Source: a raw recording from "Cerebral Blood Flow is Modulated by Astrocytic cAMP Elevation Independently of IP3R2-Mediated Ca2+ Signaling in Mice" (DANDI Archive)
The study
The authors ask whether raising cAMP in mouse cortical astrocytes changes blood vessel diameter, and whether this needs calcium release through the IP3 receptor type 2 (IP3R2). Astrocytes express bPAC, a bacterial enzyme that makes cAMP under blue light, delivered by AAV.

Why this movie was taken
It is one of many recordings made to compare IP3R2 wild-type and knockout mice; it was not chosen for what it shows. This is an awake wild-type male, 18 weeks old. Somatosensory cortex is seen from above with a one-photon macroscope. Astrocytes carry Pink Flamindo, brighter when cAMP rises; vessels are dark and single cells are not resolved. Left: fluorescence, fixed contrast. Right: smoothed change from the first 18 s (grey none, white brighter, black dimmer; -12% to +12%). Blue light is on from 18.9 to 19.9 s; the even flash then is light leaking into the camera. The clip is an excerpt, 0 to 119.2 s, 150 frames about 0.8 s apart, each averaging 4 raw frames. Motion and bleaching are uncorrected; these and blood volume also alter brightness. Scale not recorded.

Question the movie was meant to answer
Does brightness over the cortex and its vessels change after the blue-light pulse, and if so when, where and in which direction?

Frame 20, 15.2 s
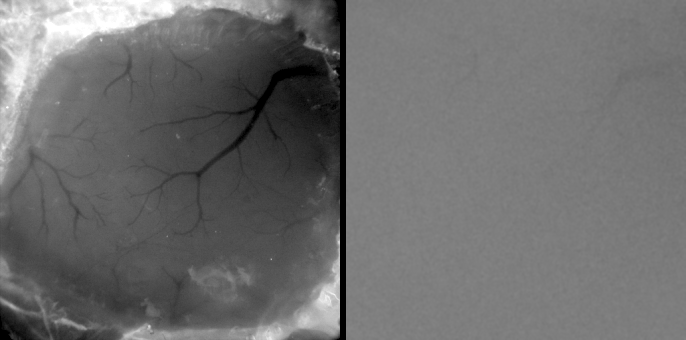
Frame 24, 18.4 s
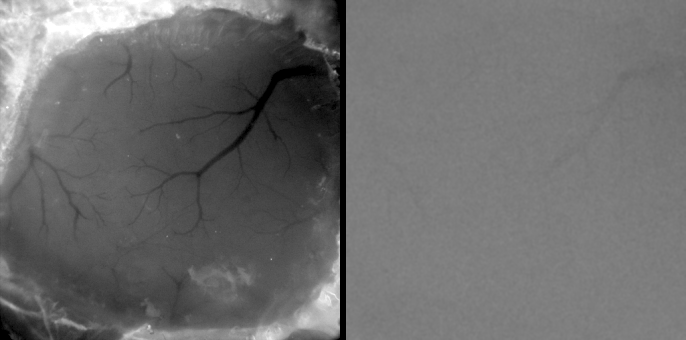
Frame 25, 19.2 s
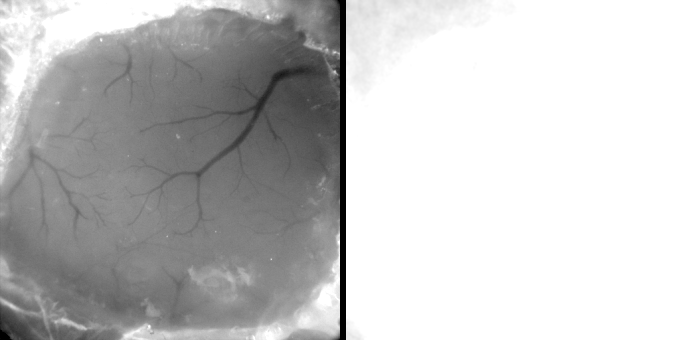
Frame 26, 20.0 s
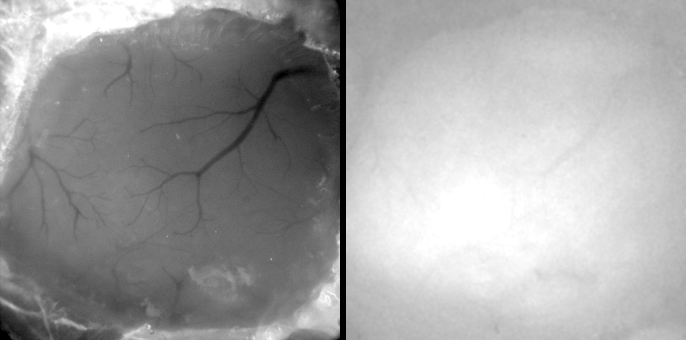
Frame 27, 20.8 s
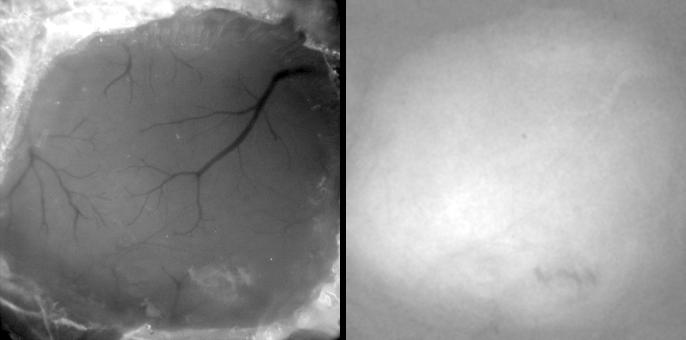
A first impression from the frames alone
Movement-linked vessel lightening looks strong at rest but weak while astrocyte cAMP is high. Seen: slight window shifts accompany lightening of the vessel tree near 8, 37, 48, 93 and 118 s. At 9.6, 91.2 and 119.2 s most of the tree is plainly lighter than tissue, and at 91.2 and 119.2 s tissue at the trunk's exit brightens too. At 36.8 and 47.2 s the vessels only blend into the tissue, with light traces on the trunk a little later. Simplest explanation: vessels lack sensor, so raised tissue signal offsets their trace toward dark. Inference: if swings remain smaller after removing that offset, high astrocyte cAMP may blunt the vascular response to arousal, which would be a change in vascular reactivity rather than resting diameter. Movement size was not measured, so weaker movements could also explain it.

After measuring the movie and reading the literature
No clear cAMP weakening of movement-linked vessel lightening
Brain-surface vessels in this awake mouse turn slightly lighter when it moves, and although this looks much weaker while astrocyte cAMP is high, measuring each event from its own starting level leaves at most a small difference, resting on two events.

What could not be tested comes first: no locomotion or pupil record was available, and this movie has only two movements in the cAMP plateau. Within those limits, the striking weakness that the first reader saw is mainly a matter of where zero is set.

When this awake mouse moves, its surface vessels become slightly lighter. Registration on vessel-free structure finds shifts of 0.10-0.17 px at all five named times, with trunk lightening best matched 0.8 s later. The lightening is centred and symmetric, so not displacement, and blur would destroy far more speck contrast than was lost, although non-vessel contrast does dip with events. A haemodynamic cause is inferred, not shown: large draining veins lose haemoglobin at locomotion onset (PMC11931294), and blood alters fluorescence by about 1% at that moment (PMC12119086).

After the pulse tissue brightens by about 8% and the vessels a little less, leaving the trunk about 1% dark relative to tissue. A 1.5% lightening then barely crosses zero: +0.30 and +0.65% against +1.2 to +1.8% at other times. Measured from each event's own pre-level, the plateau swings are 1.44 and 1.54%, inside the 1.32-2.01% of the three other events. Halving the plateau fluctuations would have been visible.

Equality is not proved. Within this movie plateau swings average 0.82-0.93 of those outside, depending on vessel and measure, and 0.84 when events are chosen by movement alone (2 against 2). Slightly smaller movements could explain that; so could a small cAMP effect. Across six movies, movement-chosen events average 1.31% in the plateau (n=5) and 0.92% outside (n=23), p=0.14; peak-chosen, movement-matched events 1.57% (n=5) and 1.45% (n=21), p=0.54. Swing per pixel is mixed between movies, and only 16 of 28 movements exceed the quiet-frame 95% limit. Events share animals, so p-values are only guides.

Processing: the fixed 18-s baseline of the right panel created the apparent weakness. The clip end cuts the 118 s event. Averaging four frames to 0.8 s may trim brief peaks, but equally throughout; left-panel clipping affects raw units, not the right-panel ratios. Uncorrected bleaching is slow relative to events.

The source paper was not found. Searches found no report of astrocyte cAMP changing movement-linked vessel swings. What remains is ordinary movement-linked lightening, a display-baseline illusion, and an untested possibility of a small effect.

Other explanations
1. Real blunting by high cAMP. For: main-movie ratios 0.82-0.93; swing per px lower in the plateau in 282 (10.2 vs 11.8-21.6) and 270 (7.8 vs 17.1, 23.9). Against: swing per px higher in main (14.5, 14.2 vs 9.2, 13.6, and 7.6 for the cut event) and in 295 (20.4 vs 1.9-17.2); pooled ratios 1.06-1.43. A large effect is unlikely; a small one is open. About 8%.
2. Weaker movement in the plateau: shifts 0.10-0.12 vs 0.12-0.17 px. Could account for a residual 10-20%; it cannot produce the display effect, which vanishes with a local baseline.
3. Displacement: no; profile symmetric (odd part 0.02-0.07%, even 0.29-0.45%).
4. Blur or defocus: unlikely. Against this dismissal, non-vessel contrast dips 0.8-1.8% at events and correlates -0.81 with lightening; but a 1 px blur lightens the trunk only 0.57% while costing 31% of speck contrast, and specks lost 0-4%.
5. Even stray light: unlikely; at 9 s the trunk gains about 95 raw units, tissue about 33 (approximate).
6. Less blood versus better-oxygenated blood: not separable with one colour.

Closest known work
Nearest, opened in passages: PMC11931294. Locomotion gives an early fall of total haemoglobin in large draining and meningeal veins of awake mice, then a rise in barrel-region vessels. Same: movement-locked, fast, a large surface vessel absorbing less. Different: multi-wavelength reflectance, no cAMP; here small branches lighten too and vessel type is unproven.
PMC12119086 (passages opened): about 1% apparent GFP fluorescence change at locomotion onset, attributed to blood. Same size and link; no cAMP.
PMC6893036 (passages opened): locomotion raises cortical oxygenation; a candidate cause.
PMC6981284 (passages opened): astrocyte cAMP by Pink Flamindo under noradrenergic activity; not vessel reactivity.
PMC9780254 (opening only): astrocyte calcium in sustained hyperaemia; not cAMP.
Left as new: nothing positive; only a small, underpowered comparison of movement-linked swings during and outside an astrocyte cAMP rise, which checks did not turn up in print.

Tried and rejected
Phase-correlation motion: too coarse. Whole-tree contrast template on the left panel: partly clipped, masks took in window edges. First trunk mask had 33 pixels and the trunk-exit mask was empty; redone. Frame-by-frame regression on shift: main 6.0+-3.2 in the plateau vs 9.5+-1.1 outside (lower but not separable), 274 KO negative in the plateau (-19+-10.7), 295 KO much higher (15.7 vs 1.5). The 118 s event is cut by the clip end. Bootstrap intervals (0.94-1.24; 1.10-1.95) treat events as independent and are too narrow. The pooled movement-triggered excess in the plateau is not claimed: p=0.14, and 295 KO's large-shift outside events pull the outside mean down.

